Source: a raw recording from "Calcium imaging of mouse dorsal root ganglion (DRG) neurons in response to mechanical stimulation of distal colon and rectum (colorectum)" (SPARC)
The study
The authors removed mouse colorectum, spinal nerves and DRGs (T12 to S1) together, kept them in 32–34°C Krebs solution, and imaged sensory neurons while stimulating the attached colorectum by distension, mucosal shear (fluid flow) and then chemicals, to characterise colorectal afferents and locate them in the ganglia.

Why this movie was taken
It is one of many recordings surveying ganglia, stimuli and animals. It shows the L2 DRG of male mouse 20200320 (22.8 weeks, zymosan group; treatment not explained). The stimulus, inferred from the file name, is probably graded distension (steps from 15 to 60 mmHg); onset times are not recorded. VGLUT2 sensory neurons express GCaMP6f (brighter when calcium rises); only a small share of a ganglion's neurons serve the colon. Widefield. Top: fluorescence, reduced in size. Bottom: same field, aligned, each spot's rise over baseline relative to its surroundings (black none, white 4%), lightly smoothed; it hides field-wide changes, and movement, focus shifts or debris can light it up. One frame in 12 of 2005 was kept (168), so brief events can be missed. No time stamps or scale; complete recordings in the series last about 30–35 s.

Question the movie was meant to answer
Do any neurons in this ganglion change calcium during the recording, and if so, where and when?

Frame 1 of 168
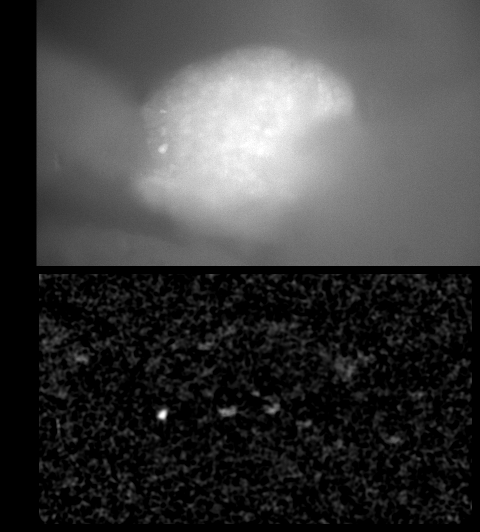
The L2 ganglion holds the packed cell bodies of sensory neurons, each with an axon that splits, one branch running to the periphery and the other toward the spinal cord. In mice, colon afferents at thoracolumbar levels generally travel in the lumbar splanchnic nerves. Stretch of the gut wall opens mechanosensitive channels in their endings. If the resulting spikes invade the soma, voltage-gated calcium channels open and GCaMP6f brightens. Distension, the probable stimulus here, therefore tests which few somata are wired to the colorectum and sensitive to stretch; most neurons, serving skin, muscle or other viscera, should stay quiet.

At the start, the ganglion glows as a whole with a fine mottling of somata, which reflects resting reporter fluorescence, not firing. One soma-sized spot near the ganglion's edge, beside what is probably a nerve or root, is both bright and clearly above its own baseline. That neuron may already have raised calcium, through spontaneous firing or a stimulus already under way, but a compact bright object also lights up with slight movement or focus drift, so one frame cannot decide. Two or three fainter patches in the middle of the ganglion are weak candidates. The rest shows no local rise above noise, though a ganglion-wide change would be hidden.

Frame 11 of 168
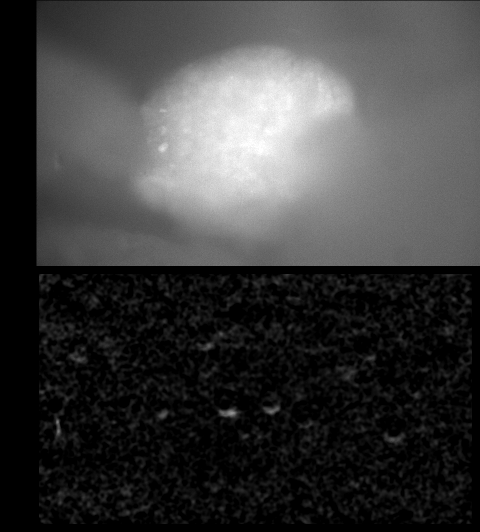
The neuron at the ganglion's edge is probably clearing calcium after a brief bout of firing. Its signal falls from about 4% to about 1% above its later resting level, fastest at first, while the soma stays in place. The fall spans about 120 of the 2005 original frames, roughly 2 s if the recording is complete. That suits calcium pumps and mitochondria clearing the ion after spiking stops, with GCaMP6f adding its own off-delay. The firing itself came before the first frame, so its link to distension is unknown. Bleaching or focus drift explains it less well, because two other bright spots along the same edge barely fade and the ganglion hardly moves.

The central patches I listed as weak candidates now look unlike neurons: they persist as crescents facing the same way, and a similar one lies beyond the ganglion's clear outline, pointing to slight movement against fixed specks. No other soma shows a convincing rise, so there is no recruitment of stretch-sensitive afferents yet.

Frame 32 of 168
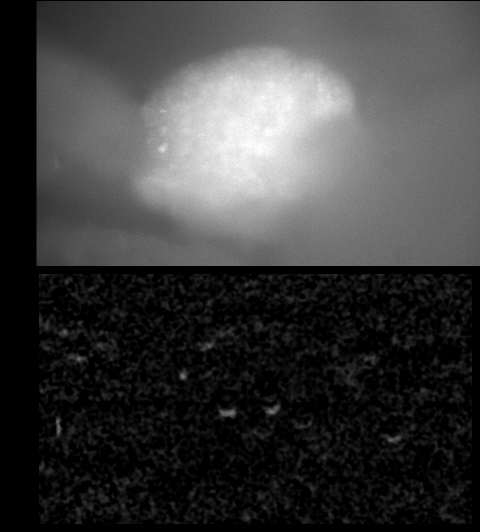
A second neuron has probably just fired. In the last third of this interval a compact, round soma-sized spot rises above baseline a little inside the ganglion's edge, on the same side as the first bright neuron. It goes from noise to clear signal within about 48 original frames, under a second if the recording is complete, and is slightly dimmer about half a second later. A fast rise suits a short burst of spikes opening voltage-gated calcium channels in the soma, and the slight dimming may be the start of clearance. Movement is a weaker explanation, because the fixed crescents barely change as this spot appears.

The first neuron has sunk close to noise and has not rebounded, which fits calcium clearance but does not exclude drift or bleaching. Only one new soma responds, so this could be a colonic afferent reaching its stretch threshold or a neuron firing spontaneously. Without stimulus timing, the two cannot be separated.

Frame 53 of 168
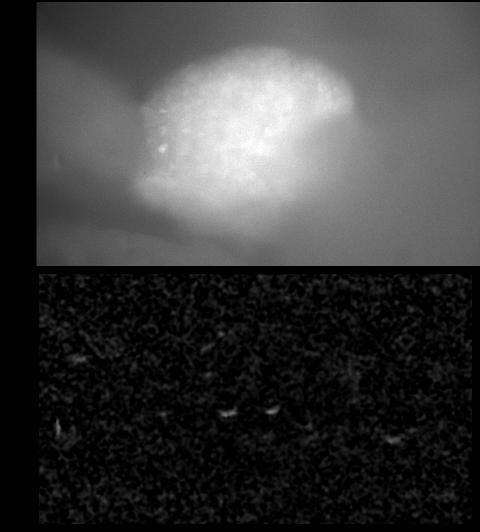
The second neuron has returned to rest, which makes a brief burst of firing the best reading. Its signal above baseline is clearly weaker within about 36 original frames and lost in the noise by about 84, roughly 1.4 s if the recording is complete. It does not clearly rise again before this interval ends. A fast rise and somewhat slower fall suit one or a few spikes followed by pumps and other buffers clearing calcium, with GCaMP6f releasing the ion; in lumbosacral ganglia imaged the same way, a single spike gave more than 3% and the signal returned to baseline within 1–2 s (PMC6513768). The fixed crescents persist throughout, and the ganglion shifts by only about a tenth of a soma's width, after the neuron has faded, so movement explains the event poorly.

A stretch-sensitive afferent that adapts slowly would be expected to keep firing while the gut wall stays stretched, holding soma calcium up. This neuron did not, so it either adapted quickly, saw only a brief stimulus, or fired spontaneously. The first neuron stays at a barely detectable trace and no other soma rises convincingly; over about 4 s the ganglion shows no further recruitment.

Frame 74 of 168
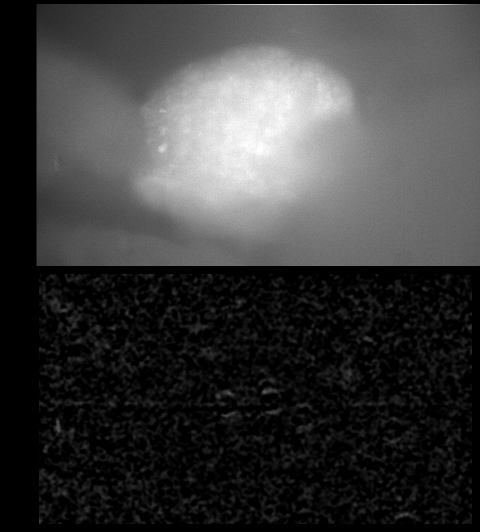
The second neuron probably fires weakly twice more before the ganglion is moved. It brightens for about 48 original frames and again for about 72, under a second and a little over one second if the recording is complete, each time reaching roughly half its first rise. The crescents do not change with it, and nearby tissue stays flat, so these look like one or two further spikes rather than displacement. Repeated small events at irregular gaps suit ongoing activity better than one rapidly adapting response to a stimulus. The first neuron stays bright at rest without rising clearly, and no other soma loads calcium.

The tissue then shifts. Within about 36 original frames, roughly 0.6 s, the ganglion moves by about a quarter of a soma's width; the central crescents weaken and become facing pairs, and several faint spots fade with them. Neurons would not switch shape together like this; specks fixed in the optics would, once the ganglion shifts and is realigned. The colorectum could be tugging on its nerves as pressure steps, or the preparation could have been knocked; no afferent is visibly recruited with the move.

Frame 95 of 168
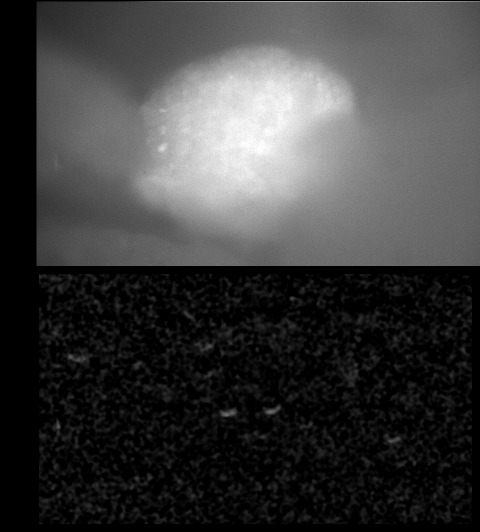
The ganglion is released from its pull while its neurons stay quiet. Its displacement creeps up to about half a soma's width over about 168 original frames, then reverses within roughly 60, about a second if the recording is complete. The crescents flip with it, inside and outside the ganglion, and face the way they did early in the recording, so the tissue has gone back to its starting position. From the first shift to the release the pull lasted nearly 5 s. A fast onset, a creeping hold and a fast elastic return suit a load applied and removed; distension steps used in a matching preparation last 5 s (PMC6513768), so this is probably one, though a knock or bath flow is not excluded.

No soma-sized spot rises and decays as the second neuron's did. A faint diffuse patch near the ganglion's far tip fades and returns along with the shift, so it is more likely tissue position than calcium. Both earlier neurons stay near noise. If the gut was stretched here, no L2 afferent in view fired enough to show it clearly.

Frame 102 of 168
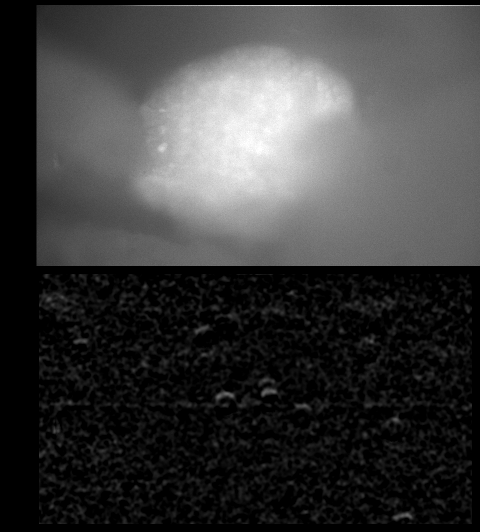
The ganglion has been pulled again, and its neurons show no calcium response so far. The crescents hold almost steady for about 48 original frames, weaken, then reappear displaced and facing the opposite way within about 24 more; the jump itself takes about 12, roughly 0.2 s if the recording is complete. New arcs appear with them, including one well outside the ganglion, and a faint straight line, probably a fixed camera row, crosses ganglion and background alike. The diffuse patch near the far tip fades at the same time, supporting my view that it follows tissue position.

This pull starts a little over 6 s after the last one began. In other distension recordings of this same ganglion, the tissue is displaced at the same spacing, so a timed pressure step now fits better than a knock or a contracting colon. Slow C-fibre conduction plus GCaMP6f's rise could delay a somatic signal by some tenths of a second, so the current silence does not yet rule out recruitment. Neither earlier neuron has rebounded.

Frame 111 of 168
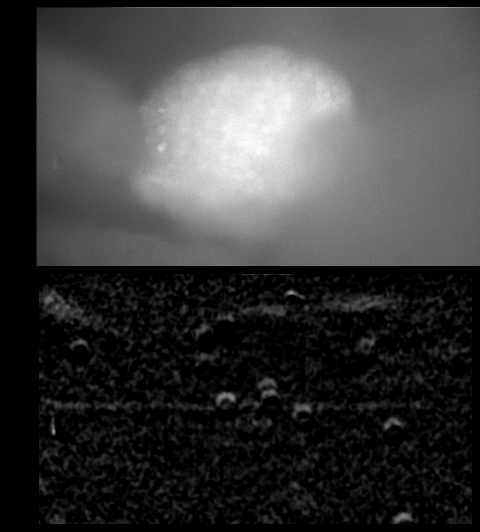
The ganglion keeps being displaced, and no neuron in view answers with calcium. Over about 108 original frames, near 2 s if the recording is complete, the fixed-speck crescents strengthen without changing direction and gain dark shadows. Diffuse bands appear along the border of the nerve or root and around the ganglion's upper edge, where a small shift changes brightness most. A thin streak inside the nerve also brightens steadily, but alongside these marks, so it is probably a displaced fleck or fibre rather than axonal calcium.

The earlier jerk did not recoil: displacement grew from it. That could be tissue creeping under sustained load, such as a distended colorectum pulling on its nerves, or bath drift. If that jerk was a pressure step, conduction and GCaMP6f delays should now be over, so the silence argues more strongly against recruitment of colonic afferents here, though shadows could hide weak responses. The two earlier neurons remain near noise.

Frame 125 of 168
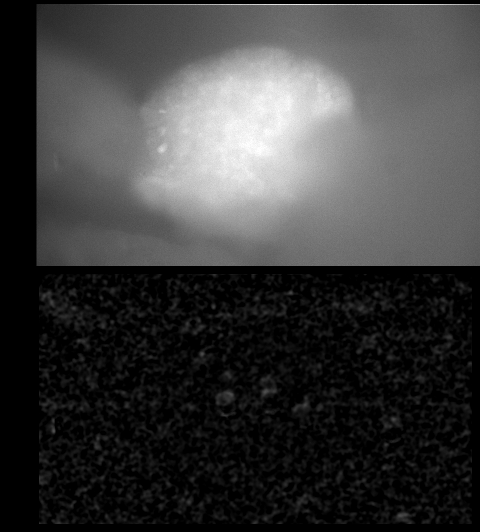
The ganglion has sprung back close to its earlier position, and no neuron has clearly raised its calcium. Its displacement first grows a little further, to about one soma's width, then holds before most of it is lost within about 12 original frames, some 0.2 s if the recording is complete. The speck marks and bright borders almost vanish with that return. The streak in the nerve and the patch near the far tip fade with them, so both reflected position rather than calcium. A central mark that had rounded into a soma-like ring also goes at once, too much in step with the rest to be a neuron clearing calcium.

The pull lasted nearly 5 s, like the one before it, and moved the tissue further. Repeated loads of equal length and growing size are what graded distension steps should do to the nerves, and make bath drift unlikely. With the shadows lifted, no soma, including the two earlier ones, shows clear lingering calcium, so strong sustained firing in view during that load is unlikely.

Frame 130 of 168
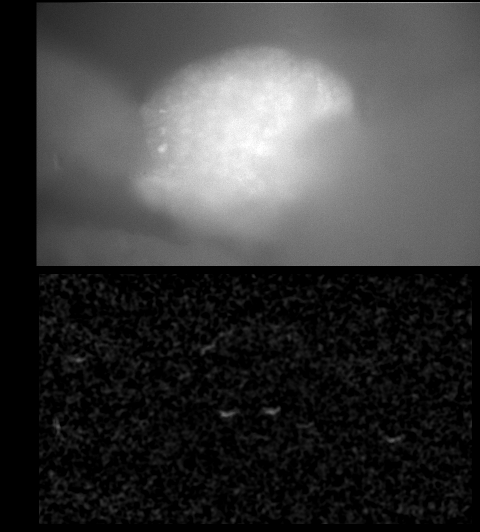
The ganglion finishes returning to where it lay before the last pull, while its neurons stay quiet. Within 12 original frames, about 0.2 s if the recording is complete, the speck marks reappear as arcs facing one way, the same way as between the two previous pulls. They sharpen slightly over the next 24 or so and then hold. Matching arcs lie inside the ganglion, over the probable nerve or root and beyond the tissue, so no group of somata could be producing them. A thin curved streak just inside the ganglion's upper edge emerges with them and is probably displacement too. The last central ring fades as the arcs sharpen, again unlike one neuron clearing calcium.

Most of the recoil was over at once and the remainder took a few tenths of a second, which fits unloading of an elastic nerve and colon preparation. Neither earlier neuron rebounds and no new soma clearly brightens, so there is no sign of an afferent firing at release.

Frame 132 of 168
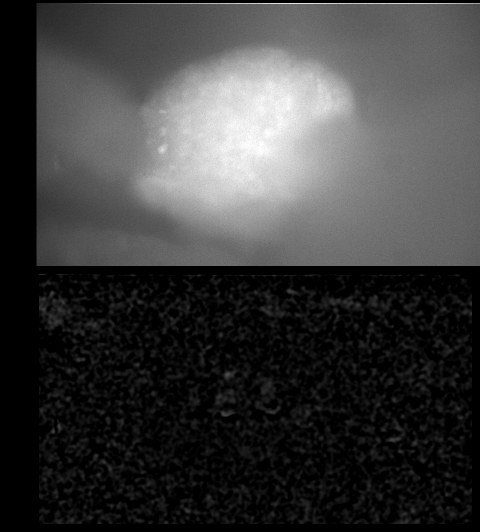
One soma in the middle of the ganglion may be starting to raise calcium. A small compact spot appears in the latest frame, about 1.5% above the surrounding tissue where it had been near 0.5%. It is weak and lies in line with a shifting speck, so a single frame cannot make it a response.

The ganglion itself has barely moved: over about 24 original frames its position changes by less than a tenth of a soma's width. The speck arcs hold, then weaken together, and faint patches appear above the two central ones, with diffuse bands beyond the ganglion's upper edge and over the probable nerve or root. These marks are shared by ganglion, nerve and background, so they belong to displacement; smoothing in time can spread them between neighbouring frames. About 6 s have passed since the previous pull began, the same interval as before, so a new pressure step could be starting. Neither earlier neuron rebounds.

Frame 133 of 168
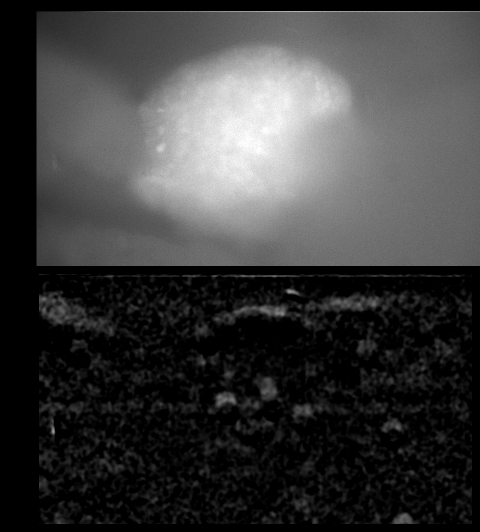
The ganglion is pulled hard, and the small central soma I held open keeps its signal. Within 12 original frames, about 0.2 s if the recording is complete, the tissue jumps by about one soma's width, already slightly beyond the peak of the previous pull, and the soma mottling looks softer, as motion or lost focus would make it. This comes at the same spacing as the earlier pulls and is the largest jump so far, which fits the next step of a graded distension, though the pressure was not recorded.

Bright bands line the ganglion's upper edge, the nerve border and the tissue beyond. Soma-sized patches appear together, several with dark shadows on the same side, and similar ones lie outside the ganglion. This fits fixed dark specks moving off places they used to shade, rather than neurons firing in synchrony. The central spot is different: it is smaller, has no shadow and stays about 1.5% above its surroundings. That is still weak, and a real answer would need to outlast the displacement or grow.

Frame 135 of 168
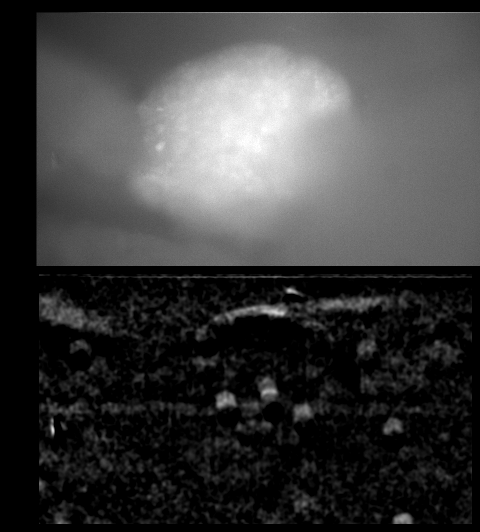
The ganglion is still under the strong pull and is dragged further, with no soma showing a strong calcium rise. It advances by similar small amounts in each 12 original frames, about 0.2 s if the recording is complete, together about a quarter of a soma's width. A fast jump followed by a slower advance fits elastic nerve and connective tissue taking up a load, probably a distension step.

The soma-sized patches strengthen together with the ganglion's upper rim and with matching marks outside it, and their shadows deepen on the same side. The strongest central patch has a bright band across it, more like overlapping speck positions than a filling soma. The small central spot persists at just over 1%, slightly weaker than at the jump, so it neither grows nor disappears. Neither earlier neuron brightens clearly. By now, some 0.4–0.6 s after the pull, a brisk afferent response might be starting to show; none stands out, but a slower or weaker one could still be hidden.

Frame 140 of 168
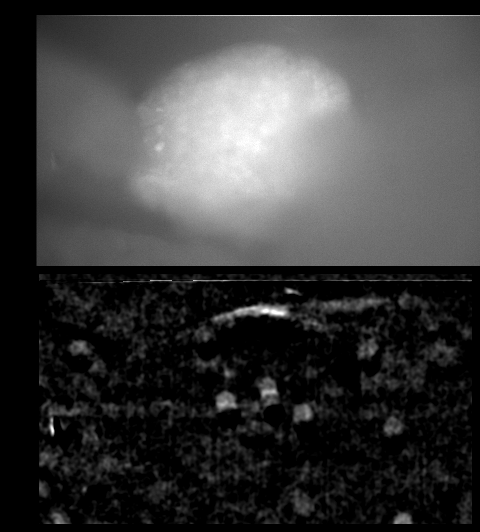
The ganglion creeps under the strong pull while the small central soma slowly gains signal. Over 60 original frames, about 1 s if the recording is complete, this third neuron climbs from about 1.5% to more than 2% above its surroundings. It stays compact and in place, so it is becoming a real candidate for calcium. A slow climb from the onset of a load suits a soma adding calcium with repeated spikes, although the displacement marks make the early part uncertain.

The tissue meanwhile shifts a little further in the same direction, without another jump, as viscoelastic nerve and connective tissue would under a sustained load, probably a held distension step. The diffuse band along the nerve or root fades steadily while the ganglion's upper rim brightens slightly, so nerve and ganglion are probably not moving as one block. The soma-sized patches barely change and keep their shadows, unlike somata filling or clearing. Near the edge where the first two neurons lie, a faint arc appears, too irregular to call a response. Brisk, widespread recruitment in view is unlikely.

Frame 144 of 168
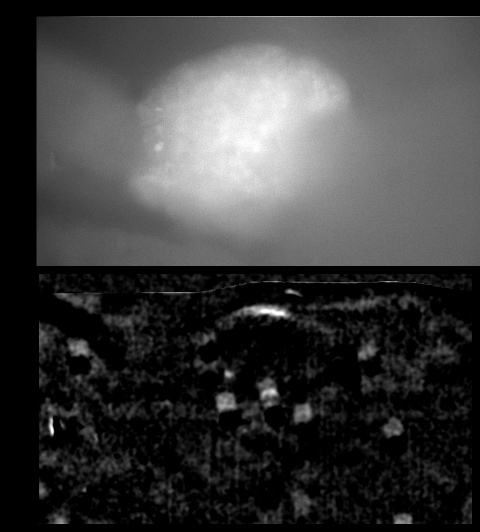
The third neuron keeps loading calcium under the strong pull. Its signal brightens steadily over 48 original frames, roughly 0.8 s if the recording is complete, to more than 3% above the surrounding tissue. It stays in place and has no clear dark shadow, unlike the larger patches nearby, which barely change. A climb this gradual suits repeated spikes adding calcium faster than the soma clears it: in lumbosacral ganglia imaged the same way, spikes above about 0.5 per second already summate (PMC6513768). A stretch-sensitive afferent could do this during a held distension, but so could a neuron that happens to be active. The same soma also brightens in other recordings of this ganglion with much less movement, which makes a carried bright object unlikely.

A fourth candidate flickers just inside the ganglion's edge. It reaches about 2% as a small arc and is already weakening, so it may be a brief burst or a displacement mark. The creep continues: the dark band along the nerve or root deepens while the diffuse band beyond the ganglion's upper edge fades. Neither earlier neuron clearly rebounds, so any recruitment in view is sparse.

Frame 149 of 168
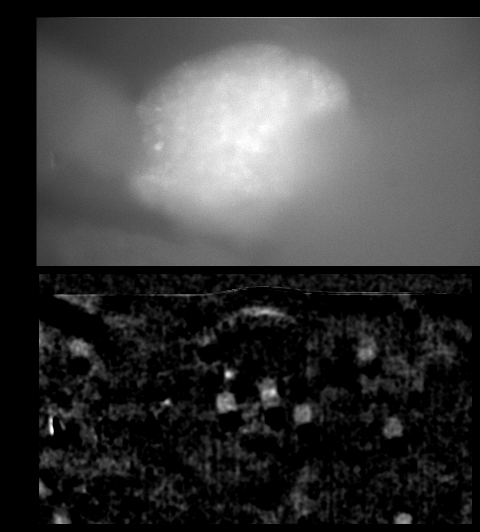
The third neuron keeps its signal and gains slightly over 60 original frames, about 1 s if the recording is complete, reaching about 4–4.5% above its surroundings. The ganglion's upper rim and the diffuse band beyond it fade, mostly in the first 24 or so, and the neuron does not follow them, which strengthens the case for calcium. A soma still filling or held near plateau, roughly 3 s after the pull, would suit an afferent that keeps firing while the gut stays stretched, or one that is active for another reason.

The fourth candidate, just inside the ganglion's edge, first drops back to near its baseline and then returns, rising to about 3% within about 24 original frames, some 0.4 s, while the larger shadowed patches barely change. It is now a small, compact spot rather than an arc. A fall and quick return while the tissue only creeps suit two separate bouts of spikes better than displacement. The cell lies close to the first neuron but is not the same one. Any recruitment in view remains sparse.

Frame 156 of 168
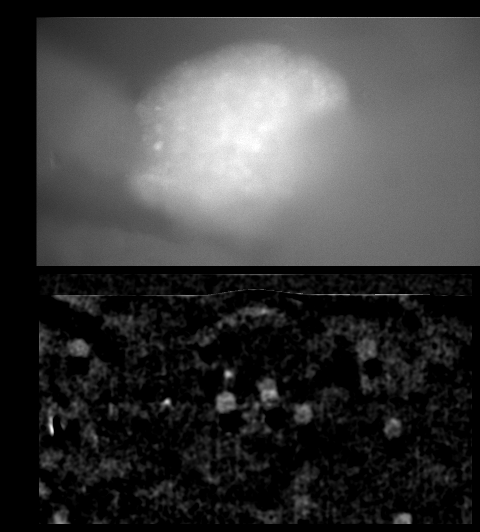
The third neuron still has raised calcium and may be starting to clear it. Its signal above its surroundings eases by roughly a fifth over about 48 original frames, near 0.8 s if the recording is complete, then levels off, while most shadowed patches beside it hold. A fall without a matching change in those displacement marks favours calcium, though the ganglion's upper rim also fades a little. If the gut is still stretched, a slow sag would fit a partly adapting afferent whose firing slows rather than stops.

The fourth candidate flickers around 3–4% but stays visible for all of the roughly 1.4 s shown, whereas the second neuron had sunk into noise in about that time. This second bout is therefore longer than the first, as repeated spikes would make it. A bright resting soma held off its position is a poor explanation, because at rest the tissue here is no brighter than its surroundings. No further soma lights up, so even under a sustained load, any recruitment here remains sparse.

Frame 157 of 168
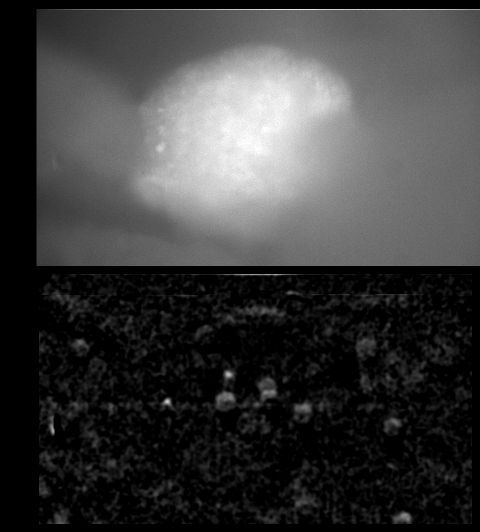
The ganglion recoils part of the way from its strongly pulled position, while the third neuron and the fourth candidate keep their signals. Within 12 original frames, about 0.2 s if the recording is complete, the displacement falls by roughly half. The ganglion's upper rim dims, and the shadowed patches fade or split into bands. The release comes about 5 s after the pull began, as with the two before it, so this is probably a distension step ending, with elastic nerve and connective tissue losing their load.

If displacement alone had lit those two spots, they should have changed with the patches. Their persistence favours calcium, which clears over a second or more and so should outlast 0.2 s of release. The third neuron's slight decline does not clearly continue, and no afferent newly fires at release.

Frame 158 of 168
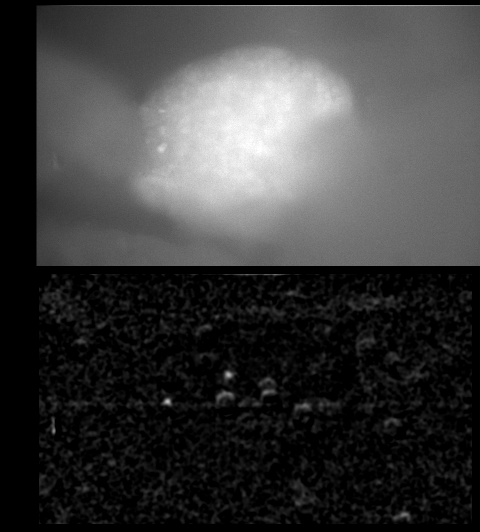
The ganglion recoils most of the remaining way toward its resting position, while the third neuron and the fourth candidate still hold their signals. Over 12 original frames, about 0.2 s if the recording is complete, the displacement halves again. The large patches collapse into thin crescents, the ganglion's upper rim nearly disappears, and matching marks outside the tissue fade. Release in two quick steps suits elastic nerve unloading, perhaps as the colorectum deflates.

The two compact spots stay in place and dim only slightly, so position explains them less well than calcium left over from firing during the pull, which pumps should take a second or more to clear. Both are more than 2% above their surroundings. The fourth candidate lies on a faint straight band, probably a fixed camera row, that crosses ganglion and background, but the band is several times weaker than the spot and adds little to it. A smooth decline once the tissue stops moving would support calcium in both; so far, neither clearly clears.

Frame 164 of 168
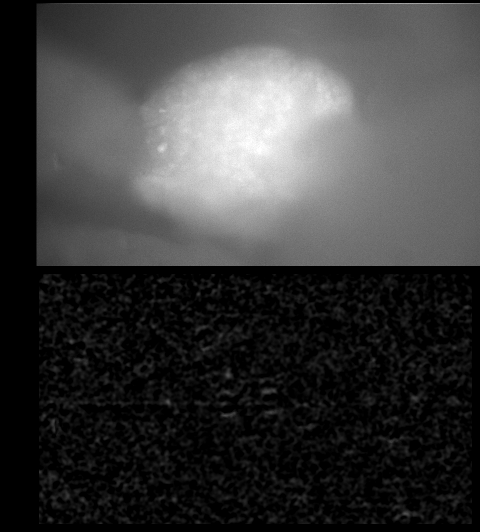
The third neuron and the fourth candidate are clearing calcium now that the pull has been released. The fourth dims first, mostly within about 36 original frames, and ends as a trace. The third holds at first, then sinks smoothly toward noise by 72, roughly 1.2 s if the recording is complete. Both stay compact and in place. Pumps and buffers emptying somata after spiking stops, slowed by GCaMP6f's off-delay, would produce this decline.

This is the decline I was waiting for, and it lags the fast recoil, which left both spots nearly unchanged. The tissue is now almost still, within about a tenth of a soma's width, and when the ganglion lay at this same position earlier, during the first part of a weaker pull, neither spot was lit. Position therefore explains them poorly.

Signals that rise during a load and fall after release are what stretch-sensitive colonic afferents should give if the load was distension. They do not prove it, because neurons firing in bouts of their own could fade here by chance. No other soma responds.

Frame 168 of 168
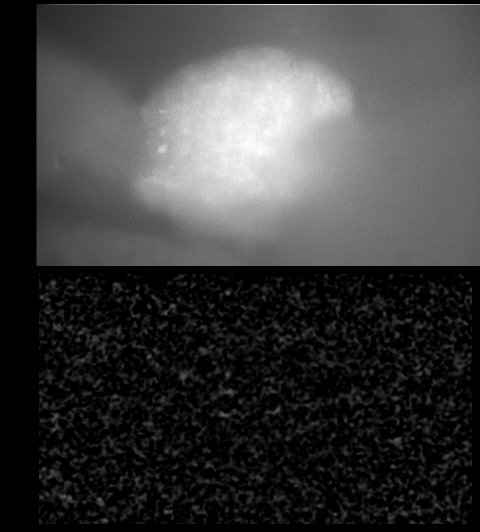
The ganglion ends the recording near its resting position with its neurons close to baseline. The third neuron stays faint for about 36 original frames, then is barely separable from noise in the last one. That suits the slow tail of calcium clearance, although the grain also coarsens in that frame, perhaps because smoothing runs out. The fourth loses its compact shape and fades towards noise in the same smooth way. The camera row beneath it was too weak to explain its earlier signal, so its fading with the row takes little away from it.

The speck crescents change shape again, showing slight residual movement. A faint soma-sized patch appears in the last, noisiest frame at the place of the second neuron. It may be firing once more, but one frame cannot show that.

Overall, the second neuron's brief events came without a strong pull and without a known trigger. The third and fourth rose during the strongest pull and fell after release, so both probably changed calcium; whether the colorectum drove them is unproven, because stimulus times are missing. Any visible recruitment in this L2 ganglion was sparse.

